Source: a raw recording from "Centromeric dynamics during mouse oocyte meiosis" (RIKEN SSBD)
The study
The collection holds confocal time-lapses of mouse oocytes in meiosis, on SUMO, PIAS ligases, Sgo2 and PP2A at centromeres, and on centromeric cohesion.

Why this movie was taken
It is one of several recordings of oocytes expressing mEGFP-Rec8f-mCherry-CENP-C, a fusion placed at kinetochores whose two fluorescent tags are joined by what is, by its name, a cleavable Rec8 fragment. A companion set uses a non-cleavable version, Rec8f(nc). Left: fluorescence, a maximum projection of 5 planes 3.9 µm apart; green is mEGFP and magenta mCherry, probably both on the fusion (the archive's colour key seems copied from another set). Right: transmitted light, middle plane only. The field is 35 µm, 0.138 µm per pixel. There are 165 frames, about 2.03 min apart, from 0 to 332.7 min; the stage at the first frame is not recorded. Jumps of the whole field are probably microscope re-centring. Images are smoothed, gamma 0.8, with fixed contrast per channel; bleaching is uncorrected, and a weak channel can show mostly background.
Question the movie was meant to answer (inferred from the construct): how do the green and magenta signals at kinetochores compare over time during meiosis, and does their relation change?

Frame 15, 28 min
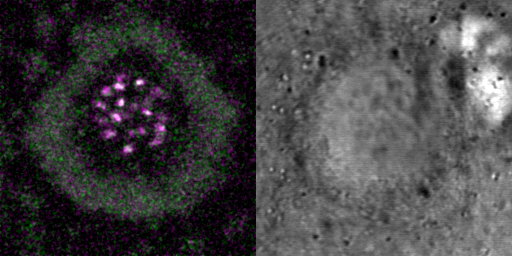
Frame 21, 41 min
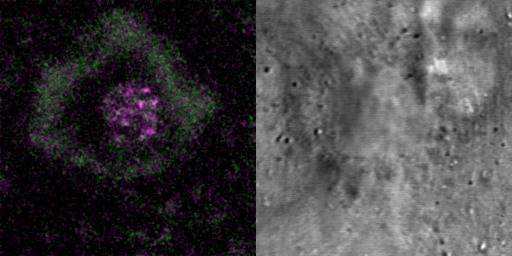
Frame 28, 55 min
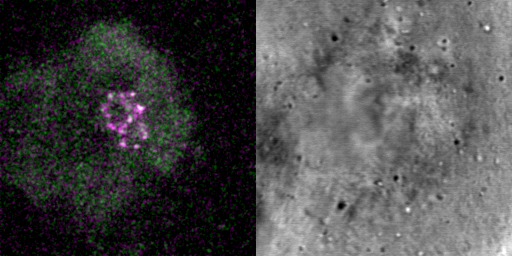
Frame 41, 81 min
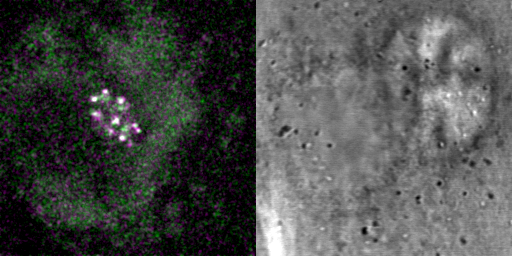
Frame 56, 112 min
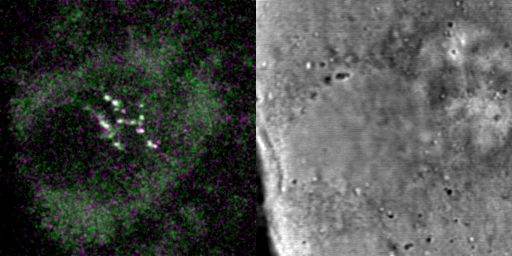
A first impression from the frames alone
Kinetochores regain mEGFP within about half an hour while mCherry stays level. Seen: after the collective loss, mEGFP relative to mCherry climbs from about 0.5 at 55 min to about 1.0 by 79-85 min, mainly because mEGFP nearly doubles. Known: CENP-C is an inner-kinetochore protein, and mCherry generally matures more slowly than mEGFP. Inference: intact fusion may replace cut molecules at a nearly fixed number of sites. Alternatively, new molecules may load and show mEGFP before their mCherry matures, or mCherry bleaching may hide net loading. If exchange is the cause, inner-kinetochore CENP-C turns over quickly in the short gap between the two meiotic divisions.

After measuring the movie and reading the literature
Cut sensor molecules leave kinetochores between meiotic divisions
After the green half of a kinetochore sensor is lost as a mouse egg's chromosomes separate, the green-to-red ratio recovers over tens of minutes in 4 of 4 cuttable-sensor eggs without the growth in red that simple addition would need, so cut molecules must leave, while arrival of intact ones was seen directly in only 2 of the 4.

The sensor carries mEGFP and mCherry on either side of a Rec8 fragment, with CENP-C at the mCherry end. Separase cutting should free mEGFP and leave mCherry at the kinetochore. The question is what follows.

In the main movie the ratio falls from 0.98 to 0.51, stays flat for about 25 min, then climbs to 0.99 by frames 41-50. Over the whole set mEGFP rises 2.15-fold while mCherry is unchanged at 0.99-fold. The first reader's observation is therefore confirmed. Clipping does not produce it, and it appears whichever channel picks the pixels, though its size varies. The cytoplasm dims and brightens too, so part of the absolute rise is probably depth.

The ratio recovers in 4 of 4 cleavable oocytes and stays at 0.96-1.00 through the same stage in 2 of 2 non-cleavable ones. The first reader's refuting test thus fails to refute it. Slow maturation or bleaching cannot account for it, although slow drifts exist in both non-cleavable movies.

Against a general form, mEGFP rises in absolute terms in only two of the four oocytes. In L10 and L13 it stays flat while mCherry falls. My earlier spot-based count of three was too generous.

What survives in all four is a budget. If cut molecules stayed and intact ones were only added, mCherry would have to grow 2- to 7-fold (lower limits 1.55 to 2.9). It changed by 0.99, 0.77, 0.70 and 0.55. Coarse planes and projection can distort absolute sums, but would have to hide a roughly 3- to 13-fold change. Cut molecules must leave (about 90%).

How they leave is untested. Ordinary exchange with intact fusion, once separase is re-inhibited, is the best single account (about 50%). Vertebrate CENP-C is known to reside for minutes (PMC8942963), it exchanges in fly oocyte prophase (PMC10721191), and separase is re-inhibited after anaphase I (PMC12436617). The main rival is that the cut itself marks the mCherry-CENP-C product for degradation or weaker binding (about 35%); non-cleavable oocytes cannot exclude this, and then the recovery would say little about normal CENP-C turnover. Re-binding of freed mEGFP is also not excluded.

I found no report of this in mouse oocytes between the divisions, but the probable source paper could not be read and its Figure S4A may plot it. Bleaching mCherry in non-cleavable oocytes at metaphase I, between divisions and at metaphase II would separate ordinary turnover from cut-driven removal. In practice, this sensor's ratio reports a current balance, not cumulative cleavage.

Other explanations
1. Removal driven by the cut itself: the cut product Rec8 fragment-mCherry-CENP-C has a new N-terminus and may be degraded or bind less well, with or without refilling. From memory, separase-made cohesin fragments are N-degron substrates; not looked up (searches were used up). Fits the mCherry fall in L10 and L13 and is not excluded by nc oocytes, which make no cut product. About 35%. It would remove the inference about normal CENP-C turnover.
2. Freed mEGFP-Rec8 fragment re-binding. Not excluded by nc. Does not explain the mCherry fall in L10, L11 and L13. About 6%.
3. mCherry maturation lag or bleaching. Should also appear in nc; 2 of 2 stay at 0.96-1.00 at that stage. nc L5 does drift 0.95 to 1.16 over about 6 h and nc L3 falls below 0.9 in parts later, so such effects exist but are slow or opposite. About 4%.
4. Net loading with nothing leaving. Rejected in 4 of 4 by the mCherry budget. About 3%.
5. Artefact of projection, saturation or focus. Five planes 3.9 µm apart, maximum-projected, can change absolute sums of both channels as the set moves, and fixed contrast clips bright spots. The ratio survives clipped-pixel removal and whole-set measurement and is flat in nc. About 2% for the ratio; absolute changes are less secure.

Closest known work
Nearest opened: PMC8942963 (passages read). FRAP of endogenously tagged CENP-C in chicken DT40 cells: interphase residence about 390 s, Imax 0.748; mitosis over 400 s, Imax 0.620. Same: CENP-C exchanges within minutes. Differs: mitotic cells, bleaching, no meiosis.

PMC10721191 (passages read): centromeric CENP-C exchanges with a cytoplasmic pool in Drosophila oocyte prophase I. Same: exchange in oocytes. Differs: fly, long prophase, genetic method.

PMC12017502 (passages read): H2B-eGFP/mCherry separase sensor in mouse oocytes. Same sensor logic; the passages read do not mention recovery, and H2B is not CENP-C.

PMC12436617 (passages read): separase is transiently active and must be re-inhibited by cyclin B1-Cdk1 after anaphase I. Fits the lag; no kinetochore exchange in the passages read.

PMC9656630 (passages read): review, sensor imaging shows separase inactivated again on entry to meiosis II.

PMC8629431 and PMC8013787 (keyword look-ups only): no matching sensor or recovery returned.

Left as new, if the unread source does not report it: loss of cut CENP-C sensor and return of the intact ratio between the two divisions in mouse oocytes.

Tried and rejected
A symmetric sigmoid fit failed for L10; replaced by lag plus exponential.
The first mCherry budget used up to 20 picked spots and suggested an mEGFP rise in three of four oocytes (L5, L11, L10). The spot-free whole-set test keeps it in L5 and L11 only; the narrower result is the one reported.
Cytoplasm as a depth standard: rejected, it contains free cut mEGFP and new fusion.
Per-spot differences in recovery: not pursued, the spread is similar in nc oocytes.
Set-centre tracking gives jumps up to 73 px in L11 and 173 px in nc L5 at frames 5-6, from re-centring or a switch of set; it does not prove identity.
Oocyte versus polar body: not tested. L13 moves to a set in a small round cell, probably the polar body, by frame 26; L10 shows another set by frame 55; nc L5 switches at about frame 34, so only earlier frames serve as control.

